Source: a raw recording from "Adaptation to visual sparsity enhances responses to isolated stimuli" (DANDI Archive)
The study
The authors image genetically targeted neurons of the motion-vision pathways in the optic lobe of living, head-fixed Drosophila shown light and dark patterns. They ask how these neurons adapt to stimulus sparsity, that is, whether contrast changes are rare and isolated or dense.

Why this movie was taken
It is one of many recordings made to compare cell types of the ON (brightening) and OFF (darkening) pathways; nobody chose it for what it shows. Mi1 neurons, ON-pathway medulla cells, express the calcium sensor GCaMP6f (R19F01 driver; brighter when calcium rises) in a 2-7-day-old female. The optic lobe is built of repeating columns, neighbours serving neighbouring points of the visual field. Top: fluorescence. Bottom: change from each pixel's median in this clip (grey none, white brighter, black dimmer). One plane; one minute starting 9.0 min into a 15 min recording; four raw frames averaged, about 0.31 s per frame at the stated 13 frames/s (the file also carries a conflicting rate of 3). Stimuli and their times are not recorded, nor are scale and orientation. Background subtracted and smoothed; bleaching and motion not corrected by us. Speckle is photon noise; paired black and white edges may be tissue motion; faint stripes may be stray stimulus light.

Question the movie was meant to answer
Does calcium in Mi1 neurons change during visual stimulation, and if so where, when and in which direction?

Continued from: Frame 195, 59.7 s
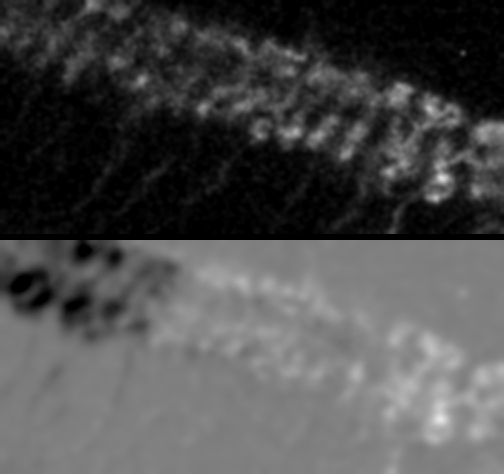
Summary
Mi1 neurons carry local brightening through the ON pathway. Work elsewhere indicates that light lowers L1's glutamate release, which, with GABAergic inhibition also needed (PMC6845231), lets Mi1 depolarise, take up calcium and excite T4. Here the Mi1 array behaved as a patchwork, with neighbouring groups loading and clearing calcium on separate schedules. Middle cells rose at 7.4-7.7 s, far half first, and recovered within a second. Two stretches rose at 14.8 s and cleared in turn. The bright end then lost about two-thirds of its signal by 17.2 s. Two stretches rose again at 23.4 s from a depleted state, but only the bright end refilled strongly at 24.3 s. The bright end loaded twice, at 44.6 and 45.8 s, then fell below median by 48.6 s, while one or a few cells past the gap responded alone at 49.2-49.5 s. From 53.2 s the bright end was mostly depleted, partly refilling around 56.0 and 58.5 s, and by 59.7 s it was depleted again while far-end cells were loaded. Local light history, acting through L1, is the probable driver.

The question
This movie answers the question partly. Mi1 calcium clearly changes in both directions, in the arbors of both tiers and in proportion along the thin neurites, and in groups ranging from a few cells to long stretches. Rises are clearest at 7.7, 14.8-15.1, 23.4, 24.3, 44.6, 45.8 and 49.5 s, and falls below median at 17.2, 22.8-23.1, 49.8 and 54.2 s. Opposite changes across a sharp border at 49.5 and 53.5 s, with arbor shapes preserved, exclude a single plane-wide artefact or focus shift there. The imaged plane did shift from about 27 to 38 s and again from about 57 s. Steady offsets in those spells, such as the elevation beside the gap, are not secure, and only quick changes within them are. Visual causation is not shown: without stimulus times, neither latency nor ON polarity can be measured, and the sparsity question cannot be addressed. The conflicting frame rates also leave absolute timing uncertain.

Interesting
1. Bright-end cells lost about 65% of their signal at 17.2 s and over 70% at 54.2 s, becoming dimmer than much of the array. They probably hold tonic calcium that inhibition removes. I am confident in the tonic calcium, because shapes were preserved and neighbours spared, but less in the cause. A test would be timed dark steps with a calcium-insensitive reference dye, with and without L1 silenced. Removing Mi1's own glutamate-gated chloride channels may not be decisive, since its ON responses survive that (PMC6845231).

2. The same arbors cleared within about 0.6 s after 23.4 s, yet held a plateau until 26.2 s after 24.3 s. Calcium entry may persist in one case, or adaptation may differ. I am confident the time courses differ, but unsure why. Isolated and repeated flashes of set duration, with voltage imaging, would separate these.

3. Linking processes brightened with both tiers at 49.5 and 53.5 s, but a residue favoured one tier at 15.4 s, and another did at 37.8 s while the plane was moving. Single Mi1 cells may clear calcium differently by depth. My confidence is low; sparse labelling with volumetric imaging would test it.

